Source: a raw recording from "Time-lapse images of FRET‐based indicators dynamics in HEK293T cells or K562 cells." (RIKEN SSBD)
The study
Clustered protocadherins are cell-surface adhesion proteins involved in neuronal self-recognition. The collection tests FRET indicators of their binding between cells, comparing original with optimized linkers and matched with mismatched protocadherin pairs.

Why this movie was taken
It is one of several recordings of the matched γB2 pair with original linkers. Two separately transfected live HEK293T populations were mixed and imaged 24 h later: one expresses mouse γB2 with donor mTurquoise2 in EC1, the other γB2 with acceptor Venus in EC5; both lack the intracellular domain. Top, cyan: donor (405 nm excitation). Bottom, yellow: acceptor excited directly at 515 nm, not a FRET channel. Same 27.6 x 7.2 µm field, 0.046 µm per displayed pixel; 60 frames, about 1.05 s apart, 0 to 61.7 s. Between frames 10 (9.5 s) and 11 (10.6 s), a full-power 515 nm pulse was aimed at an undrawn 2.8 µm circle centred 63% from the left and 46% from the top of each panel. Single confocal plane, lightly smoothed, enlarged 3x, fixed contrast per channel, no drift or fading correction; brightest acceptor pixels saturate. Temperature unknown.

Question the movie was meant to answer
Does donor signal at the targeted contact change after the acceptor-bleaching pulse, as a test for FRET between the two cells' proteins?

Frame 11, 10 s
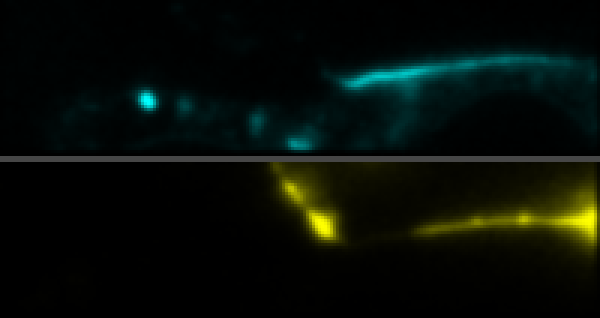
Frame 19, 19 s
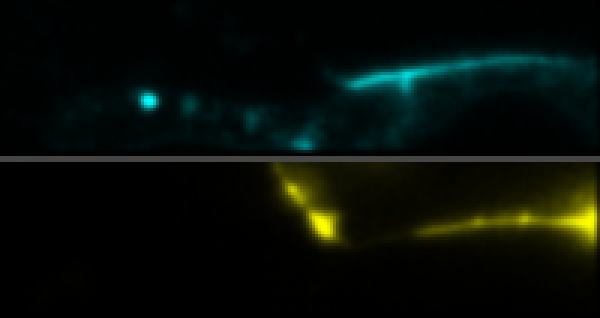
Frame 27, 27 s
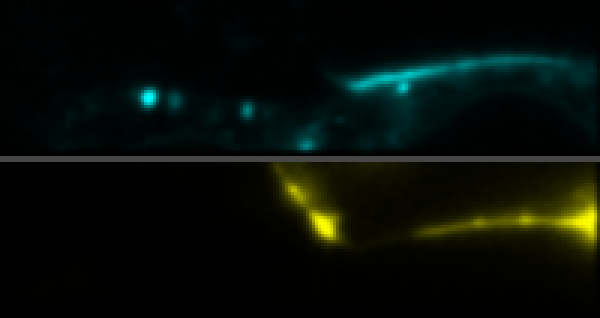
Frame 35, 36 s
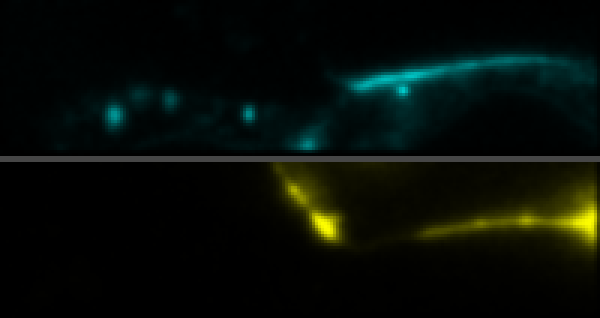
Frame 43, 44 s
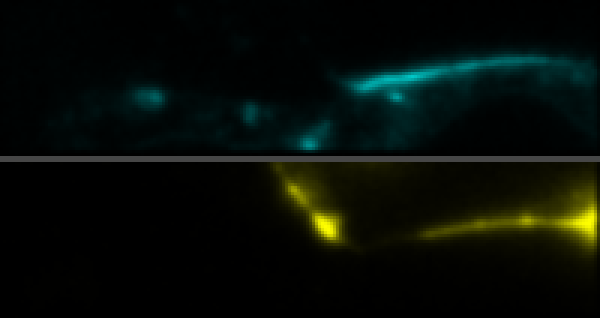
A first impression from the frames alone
Venus-tagged γB2 without its intracellular domain does not refill the bleached gap from either side in 51 s. Seen: the gap keeps only the faint trace left by the pulse, its inner edge stays sharp, and neither the unbleached contact nor the very bright Venus knot next to it feeds in visible signal. The edge and nearby Venus landmarks slide together by about 0.25 µm, so the pattern is carried with the membrane and not blurred. Known from other work: matched protocadherins bind in trans through EC1-EC4 and build larger arrays through cis contacts. Inference: extracellular contacts alone can hold most γB2 in place for a minute, with no cytoplasmic anchor. Little mobile protein nearby, or damage from the pulse, could also keep the gap empty.

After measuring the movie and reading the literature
Tail-less protocadherin stays put at cell contacts
After a laser erased the fluorescence from a 3 µm stretch of a contact between two cells, almost no labelled protocadherin lacking its intracellular tail moved in during about 50 seconds, in 6 of 6 contacts examined; whether its binding to the other cell is what holds it was not tested.

What cannot be tested comes first: no free-surface, mismatched, interface-mutant, full-length or inert-protein bleach was available, so the cause of the stillness is inferred.

Clustered protocadherins bind across contacts through EC1-EC4 and are thought to build chains with cis contacts. This movie bleached Venus in one cell's layer to test FRET; it also tests how firmly the protein is held.

The observation is right. In the gap, Venus stayed near 10% of its starting level; recovery after fading correction was 0.4% in about 50 s. The inner edge did not blur (sigma 0.42 to 0.43 µm) while it slid 0.25 µm with nearby landmarks. The bright knot does not visibly leak: with its movement removed, its flank roughly overlays the early one. Whether the slide is membrane flow or stage drift is unresolved.

It repeats in 6 of 6 contacts, with either linker design: recovery was 0.4-5.1%. Across 10 gap edges the best diffusion coefficient was 0-0.001 µm²/s at nine and 0.003 at one; 0.01 fitted at least about three times worse throughout. Stillness is not absolute: edges broadened slightly in three movies, and a mobile minority of 10-20% is possible. A positive control is clear in one of six movies, where bleached haze refilled in seconds beside a contact that stayed dark; elsewhere haze rises were weak or absent. That haze is probably an internal pool, not surface protein.

The interpretation is partly supported. The construct lacks residues 739-940, so its own cytoplasmic domain is not required. Pairing across the contact is supported by donor brightening in 6 of 6 and the paper's matched-pair specificity. A lattice is plausible: γB4 without its intracellular domain forms ordered arrays at HEK293 contacts (PMC11830823), the nearest known result. LI-cadherin refilling HEK293 contacts at 0.12 µm²/s (PMC3478510) argues against geometry alone. Damage confined to the contact layer is unlikely but not excluded; stable texture outside the circle helps.

The source paper (PMC8593154) plotted Venus after bleaching (Fig. 2d legend), so the flat trace is probably printed, but the text I read draws no mobility conclusion. E-cadherin needs trans, cis and tail interactions to exceed a nonspecific immobile level (PMC4728362), an informative contrast. No protocadherin recovery study turned up in a limited search. What is new is a live, minute-scale bound for γB2ΔICD.

Judgement: robust, repeated, of an expected kind. The decisive test is the same bleach on free surface and with trans or cis mutants, followed for many minutes.

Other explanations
1. Geometry or crowding slows any protein in a tight contact. About 20%. For: no inert-protein control. Against: LI-cadherin refills HEK293 contacts at D=0.12 µm²/s, another molecule in another study.
2. Pulse damage or crosslinking in the contact layer. About 7%. For: full-power 515 nm. Against: haze refilled in one movie; texture outside the circle is stable. Damage confined to the contact layer is not excluded.
3. Little mobile protein nearby. Not a separate cause where abundant Venus flanks the gap: a small mobile pool is itself trapping, by whatever cause. A mobile minority up to 10-20% is allowed.
4. Fading, drift, saturation or display hiding recovery. Under 3%: corrected or checked.
5. A fast pool refilled before frame 11: bounded by the residual, about 10%.
6. For the control only: haze rise could be Venus returning from a dark state or out-of-focus light rather than movement. Against: the adjacent contact did not rise equally.

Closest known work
Nearest opened on the biology: PMC11830823 (opened in part): γB4 without its intracellular domain makes stable ordered arrays at HEK293 contacts by EM. Same idea; different isoform, static; no match for FRAP, photobleaching, diffusion or mobility terms. Left as new: a live, minute-scale bound on γB2ΔICD lateral movement.
PMC8593154 (opened): same data, probably plotted, no mobility conclusion.
PMC3478510 (opened in part): LI-cadherin, short tail, HEK293 contacts; FRAP full within minutes, D=0.12. Same test, opposite outcome.
PMC4728362 (opened in part): E-cadherin FRAP; losing trans, cis or tail interaction lowers the immobile fraction from about 59% to the non-functional level near 31-35%. Same question, tail needed.
PMC3847041 (opened for a term search only, no FRAP match): N-cadherin interface mutants.
PMC8901172, PMC5106212 (not opened, abstracts only): cis/trans basis of chains.
No protocadherin FRAP at contacts was found; the search covers open titles and abstracts only.

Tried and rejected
Fading correction revealed little hidden recovery. Knot-side brightening at fixed pixels (25.7 to 46 at x=345) vanished once the knot was registered. Phase-correlation drift estimates disagreed between crops and were not used. The erf edge fit for 190222_07 failed at late frames because of the knob beside the gap; the profile fit of its left edge gave D=0.001. Haze as a control in all movies: clear only in one, so my first wording was too strong. Donor brightening cannot report donor-layer mobility, because bleached acceptors set its position. Literature searches found no protocadherin FRAP.
Could processing have produced it? Single plane, no projection or averaging. Light smoothing (0.8 raw pixel), 3x enlargement and fixed linear contrast cannot hold a gap dark; they limit the finest edge width measurable. Saturation affects the knot, not the gap or edge. The excerpt ends about 51 s after the pulse, so slower exchange is unseen.

